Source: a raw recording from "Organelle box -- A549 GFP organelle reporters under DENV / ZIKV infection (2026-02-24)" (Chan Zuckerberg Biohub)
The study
Live A549 human lung adenocarcinoma cells, each well carrying one GFP-tagged organelle marker, were imaged in 3D every 6 hours on a spinning-disk confocal, in two uninfected wells, one Dengue-virus well and one Zika-virus well. The collection allows organelles to be compared across these conditions.

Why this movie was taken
It is one of 17 uninfected control fields (wells A4 and B4) for this marker; no virus was added. Nobody chose it for what it shows, and it may be uneventful. Left panel: GFP-tagged ATG101, a marker for autophagosome formation sites, as a maximum projection that may not span the cells' whole depth; gamma 0.7, fixed contrast, brightest parts can saturate. Right panel: label-free phase of the same field, one plane, reconstructed from brightfield. Scale 0.352 µm per pixel. Only 4 frames: 0, 6, 12 and 18 h after the first frame. Cells can move, divide or detach unseen between frames, so following single cells may be uncertain. Nothing was corrected for bleaching, drift or focus. Fields of one well may overlap and are not independent replicates. No nuclear or membrane channel is shown.

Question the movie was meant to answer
Without virus, how are the ATG101 signal and the cells' number, shape and arrangement in this field, and does any of this change over 18 h?

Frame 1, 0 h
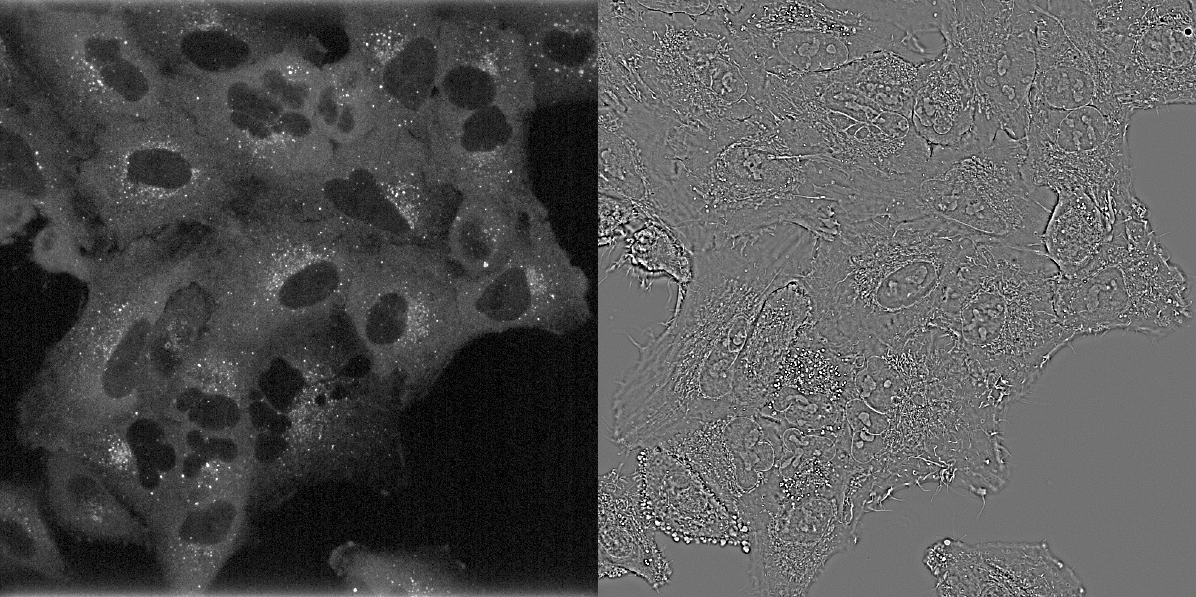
These A549 lung carcinoma cells carry GFP-ATG101. From other work, ATG101 stabilises ATG13 within the ULK1 complex (ULK1, ATG13, FIP200, ATG101), which starts autophagy. In fed cells most of the complex is cytosolic, and a fraction gathers briefly near the ER where autophagosomes form. With no virus added, the field tests how much this pattern and the cell layer drift over 18 h.

At the start, the cells form a spread, adherent sheet with about 27 nuclei or nuclear clusters and open ground over about 16% of the field, where flat edges carry fine protrusions or retraction fibres. ATG101 fills the cytoplasm diffusely and is largely excluded from nuclei. Most cells also hold fine puncta, densest beside the nucleus, which fits basal autophagy initiation in the organelle-rich perinuclear region. A still image cannot show turnover, and some puncta could be reporter aggregates or autofluorescent lysosomes.

Several cells have lobed nuclei or clusters of unequal, ATG101-poor compartments. Phase shows nucleoli in some of these areas, so many are probably lobed or multiple nuclei, either left by faulty mitoses or still re-forming after recent ones; vacuoles could account for some without a DNA marker. Some cells contain or are bordered by refractile granules. At one free margin, two compact neighbouring cells have bright diffuse ATG101, few puncta and small ATG101-poor areas. They may be freshly divided daughters, though stress or detachment also fits. No rounded mitotic cell is clear.

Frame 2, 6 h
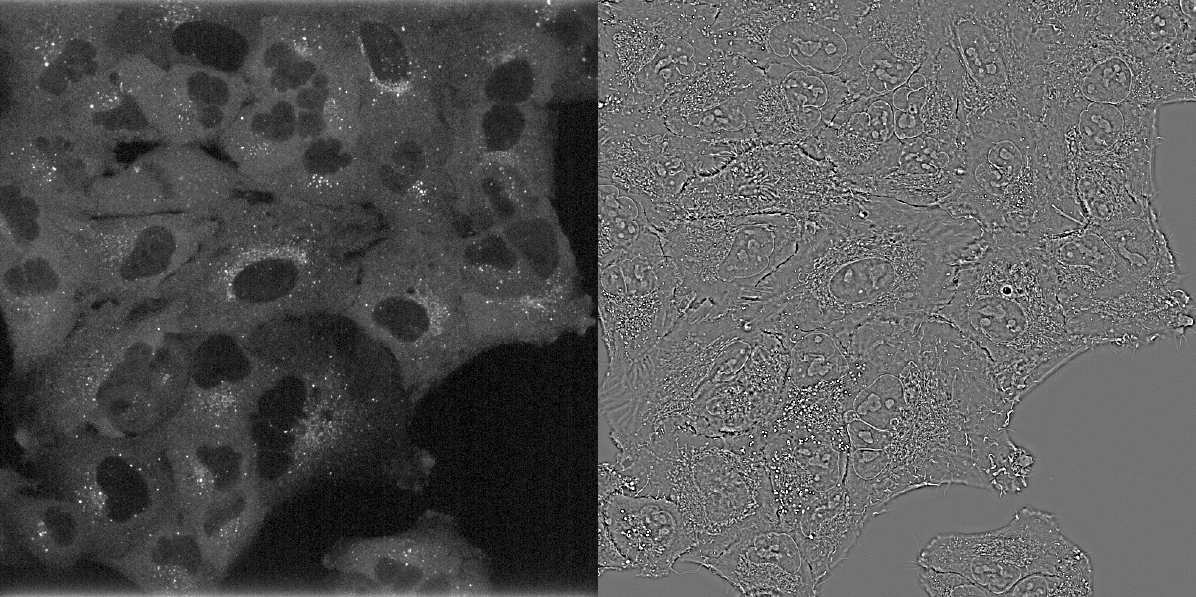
A cell in the sheet now appears to be in mitosis, without fully rounding up. It sits between freshly opened gaps, with bright, even ATG101 and no excluded nucleus. Only a faint ATG101-poor band about 16 µm long crosses it, and phase shows fine striations fanning from the same line. This is what a metaphase plate should look like, with the envelope gone and only chromatin excluding the reporter, though no DNA label confirms it. The cell holds fewer bright puncta than its neighbours. In other work, ATG13 and WIPI2 puncta show autophagy initiation repressed in mitosis [PMC7138195], although another study argues the ULK1 complex promotes mitotic autophagy [PMC7282624]. The gaps probably opened partly because this cell pulled in.

Elsewhere the sheet spreads over open ground at two margins, as motile A549 cells do, and about 34 nuclei or nuclear clusters are now visible. Division and entry from outside could both contribute. The compact marginal cells are no longer recognisable; they may have spread, moved or detached.

ATG101 otherwise stays diffuse, with puncta beside many nuclei. The central cell with the oval nucleus keeps a dense perinuclear cap, so its clustering probably reflects stable organelle organisation, though individual puncta may have turned over. Lobed nuclei persist.

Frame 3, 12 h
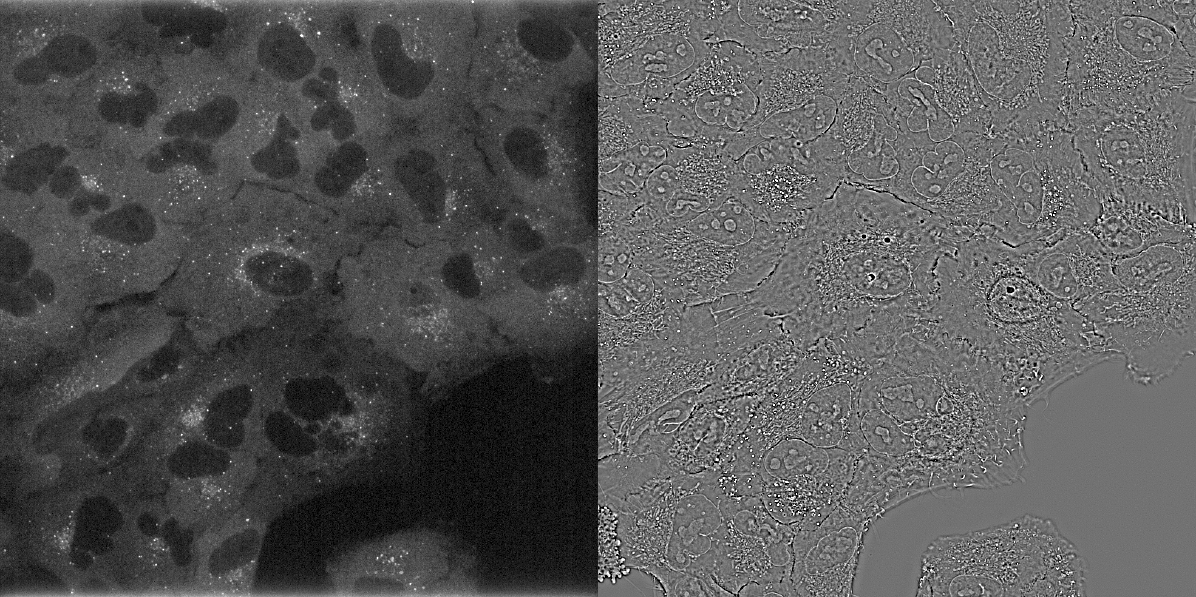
The sheet keeps reorganising and packs more evenly: cells have spread over most of one free edge, and the gaps beside the earlier mitotic cell have closed while new slits separate other neighbours. Contacts are therefore remade within hours, probably through migration and through cells respreading after division. No plate-bearing cell remains there; the cells now in that area have lobed nuclei with puncta beside them. That fits a completed division, but daughters cannot be identified. The count stays near 34, so growth in this interval is not established. The large open ground and the separate island persist. The ruffled protrusion beside that ground has given way to a smoother edge, and some cells near the opposite margin look stretched and aligned. A compact granular body at that margin may be a stressed cell.

ATG101 stays diffuse with juxtanuclear puncta, consistent with basal initiation. The central cell's cap persists but looks looser, with puncta now overlying its nucleus. A neighbour near the free edge, probably the vacuole-bearing cell seen at 6 h, has largely lost nuclear exclusion. ATG101 is nearly as strong over the nuclear region as in the cytoplasm, leaving only a small faint patch. Phase still outlines an oval, but the clear nucleoli of 6 h are gone. Entry into mitosis with envelope breakdown fits well, although a dense ATG101 cluster remains beside the oval and overlying cytoplasm is not excluded. Multilobed nuclei persist.

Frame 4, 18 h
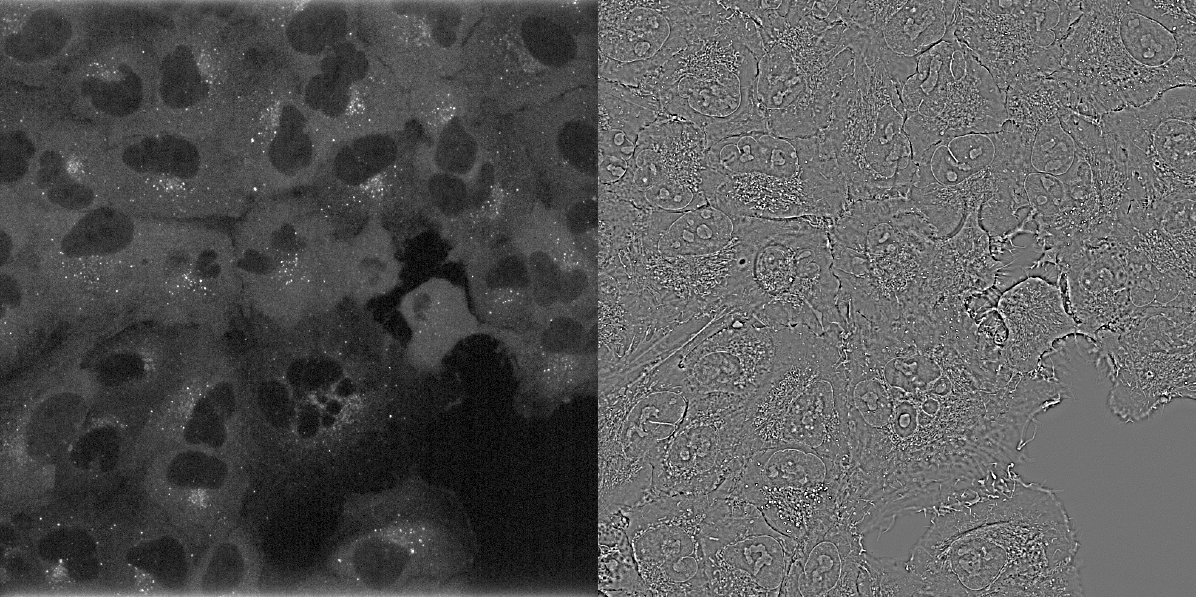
Cells near the free edge have probably just divided, and a hole has opened around them. Two neighbours there have bright diffuse ATG101, few puncta and small, irregular ATG101-poor areas, as daughters would with nuclei still re-forming. They lie where the 12 h cell had lost nuclear exclusion; that cell and its dense ATG101 cluster are no longer recognisable. The likely sequence is mitotic rounding and division, with the hole left where the cell pulled in. No mitosis was caught, so retraction or stress remains possible, and brightness may reflect thickness.

The central oval-nucleus cell is also gone. Near its place, two cells face each other across a new contact, each with small, lobed ATG101-poor areas of about 70 µm², against about 275 µm² for that nucleus at 6 h, and with puncta nearby. They may be its daughters, further along than the bright pair, but neighbours could have moved in.

The island cell spreads and meets the sheet, enclosing a small pocket, and about 39 nuclei or nuclear clusters are now visible. A cell near the edge shows more distinct round ATG101-poor compartments with puncta between them, either micronuclei or vacuoles. Most cells keep diffuse ATG101 and juxtanuclear puncta. Diffuse signal is within a few percent of 0 h, but bright puncta per cell area have fallen by about 40%. Less initiation, fewer aggregates or an imaging change could explain that.

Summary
ATG101 belongs to the ULK1 complex that, in other work, starts autophagosome formation. In these uninfected A549 cells, it stays mostly diffuse in the cytoplasm, is largely excluded from interphase nuclei, and forms puncta beside many nuclei at every time point. This fits low, basal initiation, although frames 6 h apart cannot show individual puncta forming or turning over.

The sheet is far less constant. About 27 nuclei or nuclear clusters are visible at 0 h and about 39 at 18 h, while open ground shrinks from about 16% to 6% of the field. At 6 h one cell between new gaps carries a faint ATG101-poor band, probably a metaphase plate. By 12 h those gaps have closed, and another cell near the free edge has lost nuclear exclusion. By 18 h a hole has opened there around two bright cells with tiny ATG101-poor areas, probably new daughters, and the island meets the sheet. Migration and division therefore both seem to break and remake contacts. Lobed or multi-compartment nuclei persist throughout.

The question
The movie answers this partly. The overall ATG101 pattern is the same in all four frames, and median diffuse signal stays within about 4% of its starting level. Bright puncta per cell area fall steadily, by about 40% over 18 h. Three other uninfected fields, one from this well and two from the second, also fall, by about 24–36%, so the decline is not peculiar to this field. Lower initiation as cultures settle or crowd, loss of aggregates, or focus and bleaching could explain it.

Cells remain mostly flat and spread, but their arrangement changes clearly. Cover and visible nuclei both increase. Growth by division is likely to contribute, but cells also cross the field edge, and lobed nuclei make each count approximate. Proliferation is therefore supported, not measured. As one field, it cannot represent all controls.

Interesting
1. One dim, spread cell near the free edge seems to keep several ATG101-poor compartments, which are distinct and round at 18 h. Phase outlines some like nuclei, suggesting multinucleation or micronuclei after faulty mitosis. Moderately confident; vacuoles remain possible. Test with DNA, lamin and LysoTracker labels, and check parental A549 cells for a reporter effect.

2. The probable metaphase cell at 6 h and the bright pair at 18 h hold fewer bright puncta than most neighbours. Initiation is reported to be repressed in mitosis and restored afterwards [PMC7138195], while another study argues that the ULK1 complex promotes mitotic autophagy [PMC7282624]. Moderately confident of the divisions; low confidence that initiation falls, from three cells. Test with imaging every 5–10 minutes, faster during mitosis, a histone marker and a death dye.

3. Some puncta clusters overlie granule-rich zones in phase, as beside a large lobed nucleus at 18 h. Initiation sites may lie among lysosomes, lipid droplets or lamellar bodies, or the granules may autofluoresce. Moderately confident of the overlap, not its cause. Test with untagged cells, organelle dyes, FIP200 co-staining, and starvation or ULK1 inhibition.

